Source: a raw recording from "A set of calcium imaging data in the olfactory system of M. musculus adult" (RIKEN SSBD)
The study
The authors use in vivo two-photon GCaMP imaging in adult mice to record sensory neuron cell bodies, their axon terminals in olfactory bulb glomeruli, and mitral/tufted cells, comparing activity during nasal airflow (natural breathing, artificial sniffing or continuous flow) and during odors.

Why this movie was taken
It is one of a series of short scans of the dorsal bulb in an anesthetized mouse, filming GCaMP3 (brighter when calcium rises) in mitral/tufted cell dendrites in glomeruli. No odor is listed; the airflow condition and sniff times are unknown. Both panels show the same 509 x 56 µm strip, 0.66 µm per pixel. Top: fluorescence in gray, fixed contrast, lightly smoothed. Bottom: dF/F against the mean of the whole movie, 5 µm blur: black no change, red +12%, yellow +32%, white +60% or more, blue -10%, cyan -20%. Because the reference is the movie's own mean, blue means below average, not necessarily inhibition. 120 frames, 0.061 s apart, 0.0 to 7.3 s. There is no motion or bleaching correction, so tissue movement or slow dimming can also produce color.

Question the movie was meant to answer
Without a listed odor, does calcium in mitral/tufted cell dendrites change over seconds, and if so where and with what timing?

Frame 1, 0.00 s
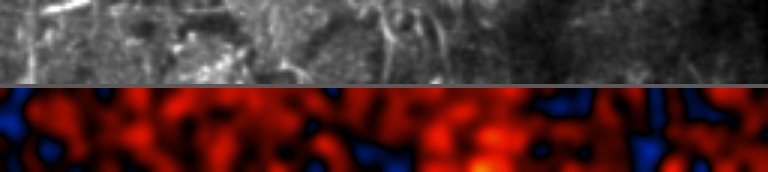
Mitral and tufted cells, the output neurons of the olfactory bulb, each send an apical dendrite into a glomerulus, where its tuft receives glutamate from sensory axons that share one odorant receptor. Depolarization and spikes that spread into the tuft open calcium channels, and GCaMP3 reports the calcium that enters, smoothed over a few hundred milliseconds. Periglomerular and short-axon cells inhibit this circuit. In other work, olfactory sensory neurons also respond to the mechanical force of airflow, so breathing alone can drive glomeruli [PMC7378796]. The scan asks whether these dendrites do so without a listed odor.

Here, finely textured neuropil, probably dendritic tufts, fills rounded territories, crossed or bordered by bright, thin processes that look like dendrite shafts. The dark gaps are probably unlabelled juxtaglomerular cell bodies or blood vessels.

Calcium signal is a few percent above the movie average across most of the strip, and highest in the neuropil just past the curved processes toward the dim end, averaging about 8% there and reaching about 20% at one spot. These tufts may be caught during or after an airflow-driven volley. However, such a widespread elevation in the first frame could also reflect later dimming, companion scans of this series also begin above their own means, and the weak patchiness is near noise, so one frame cannot establish activity.

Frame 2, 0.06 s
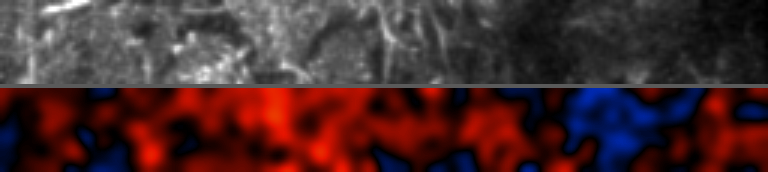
The dendrites show no clear new calcium event in this 61 ms step, but territories are beginning to move in different directions. The neuropil around the short arching process, mid-strip, rises from about 5% above its mean to about 9%, with spots near 15%. The region just past the curved shafts falls from about 8% to 4%, its peak from about 20% to 11%.

GCaMP3 could begin such a rise this quickly if sensory axons had just released glutamate, so the mid-strip tufts are worth following. The fall is harder to explain physiologically: GCaMP3 releases calcium with a half-time near 0.13 s at body temperature in vitro [PMC4630588], so a halving in one step is faster than unbinding alone. The shafts have not moved measurably, so the earlier peak was probably largely photon noise. This weakens my suggestion of a local hotspot there.

In the dim tissue beyond, a patch drops to about 7% below average, which need not mean inhibition. The broad elevation persists, fitting either slow activity or later dimming.

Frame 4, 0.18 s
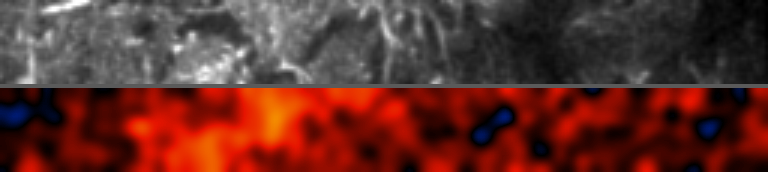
The mitral and tufted cell tufts on the bright side of mid-strip are probably starting a calcium rise. In the bright, granular tuft, GCaMP3 signal averages about 3% above the mean, then 9%, then 15%, with spots near 20%. The neighbouring neuropil, between that tuft and the arching process, climbs from about 9% to 16%. The rise builds over two consecutive steps while the processes hold their positions, so noise or movement is less likely, and dimming cannot raise a signal. The dark gap beside the tuft brightens less, as expected if the calcium enters dendrites.

Sensory axons probably began releasing glutamate here, perhaps driven by airflow, though the timing of the breath is unknown. Two adjacent territories rising together could share that drive.

The neuropil just past the arching process crests first, at about 9% at 0.12 s, and is already falling while its neighbours still climb. Glomeruli can follow the same breath at different delays, so this may be an earlier territory rather than noise. The dim tissue beyond the shafts goes from just below its mean to about 5% above it, so its earlier dip needs no inhibition.

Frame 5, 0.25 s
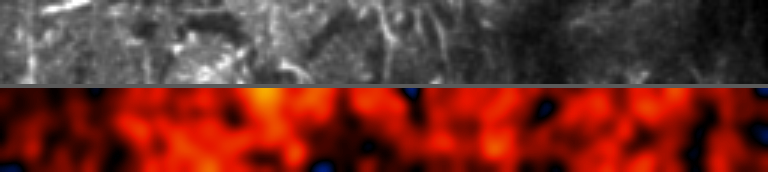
The calcium rise now reaches its crest along the strip in sequence. The granular tuft holds near 14% above its mean and the neuropil beside it near 15%, with spots around 25%. Just past the arching process the neuropil has already slipped from about 6% to 2%, while the dim tissue beyond the curved shafts climbs from about 5% to 9%, its highest yet.

The dim rise covers a stretch nearly 90 µm long, and its upper and lower halves rise together. Photon noise averaged over that area is only about 1%, so the dim tissue is probably a real territory of dendritic tufts, perhaps deeper or more weakly labelled, that crests about one step after the granular tuft.

Staggered crests suit glomeruli driven by one sensory volley with different delays; a change in illumination would lift every territory at once. The plateau fits slow calcium clearance and GCaMP3 unbinding after a brief input. One sequence cannot establish this, and a shared slow offset may still underlie it.

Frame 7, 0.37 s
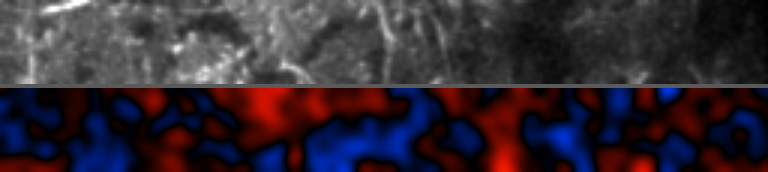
The whole strip loses its elevation within two steps, probably because a shared volley of input has ended. The granular tuft falls from about 14% above its mean to 6% and then 1%, the neuropil beside it from about 15% to 11% to 5%, and the dim territory from about 9% to just below average.

The fall is fast, but GCaMP3 can release calcium with a half-time near 0.13 s at body temperature in vitro [PMC4630588], and since the reference is the movie's own mean, reaching average need not mean that calcium has returned to baseline. The processes keep their positions to within about 0.2 µm, and fine bright structure dims in proportion with the surrounding neuropil, as expected when the indicator dims inside dendrites. A slip of focus would not scale both alike. Slow dimming alone is also too gradual.

The territories still differ. Just past the arching process, the neuropil is already about 4% below average, while the neuropil beside the granular tuft stays about 5% above. The former need not mean inhibition; it crested earlier and may simply be further through its decay.

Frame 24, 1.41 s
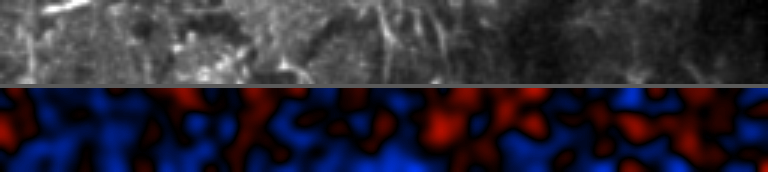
The tufts at the bright end now produce the clearest calcium event so far, almost on their own. From near average at 0.49 s they climb to about 10% above it by 0.74 s, with spots above 20%, hold around 5-6% until about 1.0 s, and are back at average by 1.10 s. The raised territory runs from the end of the strip for about 90 µm and stops abruptly beside the granular tuft. The median effective diameter of a mouse glomerulus is about 78 µm [PMC12686850], so this is probably one glomerulus, or nearly so.

Its bright detail and its background rise in proportion, without blurring or displacement, which favours calcium over movement. Because the elevation outlasts a full pulse of the neighbouring tuft, its mitral and tufted cells probably fired a burst; whether airflow or local circuitry started it is unknown.

Meanwhile the granular tuft and the dim territory beyond the shafts pulse together, cresting near 0.61, 0.98 and 1.3 s and sinking between. That spacing is close to the 0.41 s mean breathing interval of anesthetized mice in other work [PMC7378796], so airflow may be driving them. At 1.41 s most tufts are near average.

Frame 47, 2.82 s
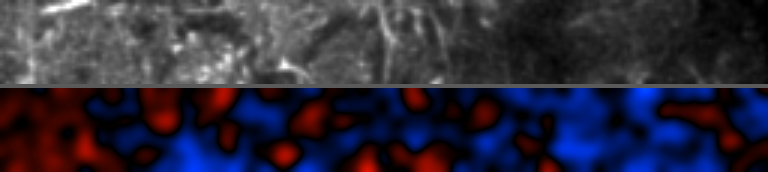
The mitral and tufted cell tufts keep pulsing. The granular tuft and the dim territory crest near 1.66, 2.02 and 2.39 s, weakly the last time, and sink a few percent below average between. Such even spacing, about 0.36 s, suits breathing-driven sensory input better than random noise or isolated spikes.

At the next crest the drive falls mainly on one territory. The neuropil from the arching process to the curved shafts goes from about 5% below average at 2.52 s to about 6% above by 2.64 s, with spots near 15%, holds for three frames, and is back at average at 2.82 s. It ends sharply at the shafts, and tissue just beyond hardly joins, while the granular tuft peaks one step later and lower. Different receptors would let glomeruli answer the same breath unequally.

The arching process and shafts do not move measurably, and fine structure and background brighten in proportion, so displacement is a poor explanation. The final drop is a little faster than GCaMP3 unbinding predicts, so part of it may be noise or a small axial shift. The interval ends with the dim territory and granular tuft about 4% below average and the bright end about 2% above.

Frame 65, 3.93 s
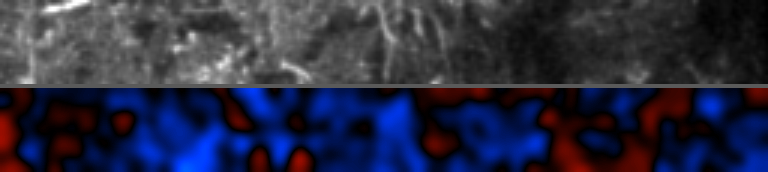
The tufts continue to pulse, now on a lowered level. The granular tuft reaches troughs near 3.3 and 3.6 s, the last about 10% below its mean, and the bright end sinks from about 2% above average to 5% below by 3.56 s. A slow loss of tonic drive could lower tuft calcium, and inhibition could contribute, but a slow common change in brightness would look similar.

The recovery runs across the territories in order. Neuropil just past the arching process crests at 3.68 s, averaging about 6% above its mean with a spot near 17%. The granular tuft comes back to average at 3.74 s, and the dim territory beyond the shafts crests at 3.80 s, at about 4%. Mid-strip tissue thus again leads the dim territory, as in the opening rise. Bulk movement or changing illumination should act on all territories together, so the repeated order favours glomeruli driven at different delays by one breath.

By 3.93 s this cycle is fading: the granular tuft is again about 6% below average, and the dim territory and bright end are near it.

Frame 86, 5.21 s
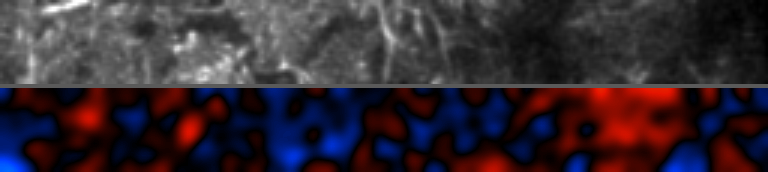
Tufts at the bright end go through a slow swing of their own, from average at 3.93 s to about 5% above at 4.17 s, to about 7% below at 4.78 s, then back to average by 5.21 s. Their glomerulus apparently has its own drive, since the granular tuft and dim territory continue to crest near 4.17, 4.54, 4.91 and 5.2 s. The dim tissue's brightening at 5.21 s, averaging about 4%, is therefore another turn of this rhythm, consistent with breathing-driven input.

A small site also behaves differently. Where bright puncta border the dark gap at the granular tuft's edge, a spot about 15 µm across rises above average from about 4.7 s, peaks near 13% at 4.91 s, and is still about 8% up at 5.21 s. It falters to about 5% at 5.09 s, when the tuft beside it dips to about 7% below average, so it seems to ride the same rhythm from a raised level. Sustained calcium in a dendritic branch, or perhaps a small tufted cell body, would do this. The puncta show no sideways shift, which makes displacement into the gap unlikely, although a small axial shift cannot be excluded.

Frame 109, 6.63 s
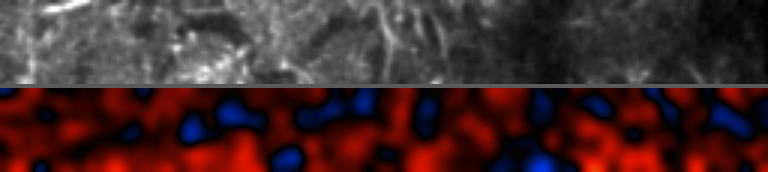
Mitral and tufted cell tufts across the strip are rising together again, averaging about 2-4% above their means, as the latest of several regular crests begins. Over this interval the granular tuft crested near 5.58, 5.95 and 6.32 s and the dim territory near 5.64, 6.0 and 6.38 s, so the 0.36 s rhythm held for cycle after cycle. That is within the 2-4 breaths per second of anesthetized rodents in other work [PMC7378796]. GCaMP3 need not clear fully between breaths, because only partial rises and falls around the mean are needed, so breathing-driven calcium is more plausible than a repeated focus shift.

The bright end stood apart, about 3-5% below average from 5.4 to 5.8 s while its neighbours crested, then recovered to about 3% above. Its glomerulus probably had weaker drive or stronger inhibition at first; the movie cannot separate these.

The small site at the granular tuft's edge stayed raised until 5.64 s, then fell below average in a single step and remained mostly low. Loss of calcium would end the episode, but this step is faster than GCaMP3 unbinding alone predicts, so a branch that fired is possible rather than shown.

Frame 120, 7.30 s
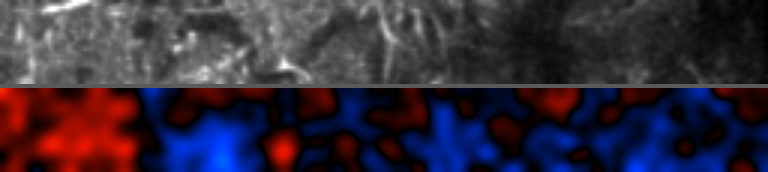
The tufts at the bright end finish in a calcium rise of their own. Two strip-wide crests, at 6.69 and 7.05 s, keep the breathing-like spacing and are strongest in the dim territory, about 9% and then 7% above its mean. After the second, most territories sink, but the bright end goes on climbing, from about 1% at 6.87 s to about 6% at 7.2-7.3 s, with spots at 10-15%.

This raised patch is about 90 µm long and stops beside the granular tuft, at the same border as the bright-end event near 0.7 s. A border that returns is what one glomerulus with its own drive would give. Its fine detail strengthens in proportion to its background rather than blurring, which argues against a tilt in focus.

The granular tuft meanwhile falls from about 7% above average to 8% below. That is the falling phase of its usual cycle, so inhibition need not be involved. Calcium is therefore the better reading for both the rhythm and the bright-end rise. Without a breathing record its drive remains unproven, and axial movement was not measured directly.

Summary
Mitral and tufted cells receive glutamate from olfactory sensory axons on dendritic tufts inside glomeruli. Depolarization and spikes admit calcium, which GCaMP3 reports with a decay of at least 0.1-0.2 s. In other work, airflow alone can drive sensory neurons mechanically.

The strip divides into territories that brighten as units, with abrupt borders beside the granular tuft and at the curved shafts. After an elevated opening that crested at 0.18-0.25 s, most territories pulsed about every 0.36 s, for about 20 cycles. The neuropil from the arching process to the curved shafts led the granular tuft by about 30 ms, and the tuft led the dim territory by another 25 ms or so. The bright-end tufts followed a slower course, rising to about 10% near 0.74 s, to 5% at 4.17 s and to 6% at the end, and sinking between. A small site at the granular tuft's edge stayed raised from about 4.7 to 5.6 s. The tissue moved sideways by no more than about 0.2 µm, far too little to produce these changes, and fine structure and background brightened in proportion. Calcium is therefore the more probable source, although a shared offset, especially in the opening, may come from the start of the scan.

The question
Probably yes. Without a listed odor, GCaMP3 signal changes in most of the tufts. The granular tuft, the arching-process territory and the dim territory pulse at about 2.8 cycles per second, with average peak-to-trough swings of about 5-7%. In other work, anesthetized rodents breathe 2-4 times per second, and many tufted and some mitral cells lock to sniffing without odor [PMC7378796]. The bright-end tufts change over about half a second or more, mostly independently of that rhythm. Two companion scans of the series show a similar rhythm with borders and delays in other places, so a fixed scanner pattern is unlikely. Uniform illumination changes or bulk movement would not give delays that step at tissue borders. Without sniff times or an airflow record, the breathing drive is not shown, and without a calcium-insensitive signal, axial movement remains possible for the shared part.

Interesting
1. The rhythm reaches territories at different times, with about 60 ms between the arching-process territory and the dim one. I am confident of the rhythm and the order, and fairly confident that they reflect calcium. Different receptors, or different mixes of tufted and mitral dendrites, could set the delays. Recording respiration alongside a calcium-insensitive red fluorophore would test the calcium; blocking nasal airflow while breathing continues through a tracheal tube would test the drive.

2. The bright-end territory, about 90 µm long within the strip, rose and fell several times within a border that returned. This fits one glomerulus with its own drive, perhaps a burst among its mitral and tufted cells, with moderate confidence. Longer recordings with controlled sniffs and mapped glomeruli would show whether these episodes follow airflow or arise locally.

3. The 15 µm tuft-edge site stayed raised for about 0.9 s, faltering and recovering with the tuft's rhythm, and did not shift sideways. Calcium in one branch or a small tufted cell is plausible, but its end in a single step keeps confidence low. Sparse labelling with a structural marker and faster volumetric imaging could decide.

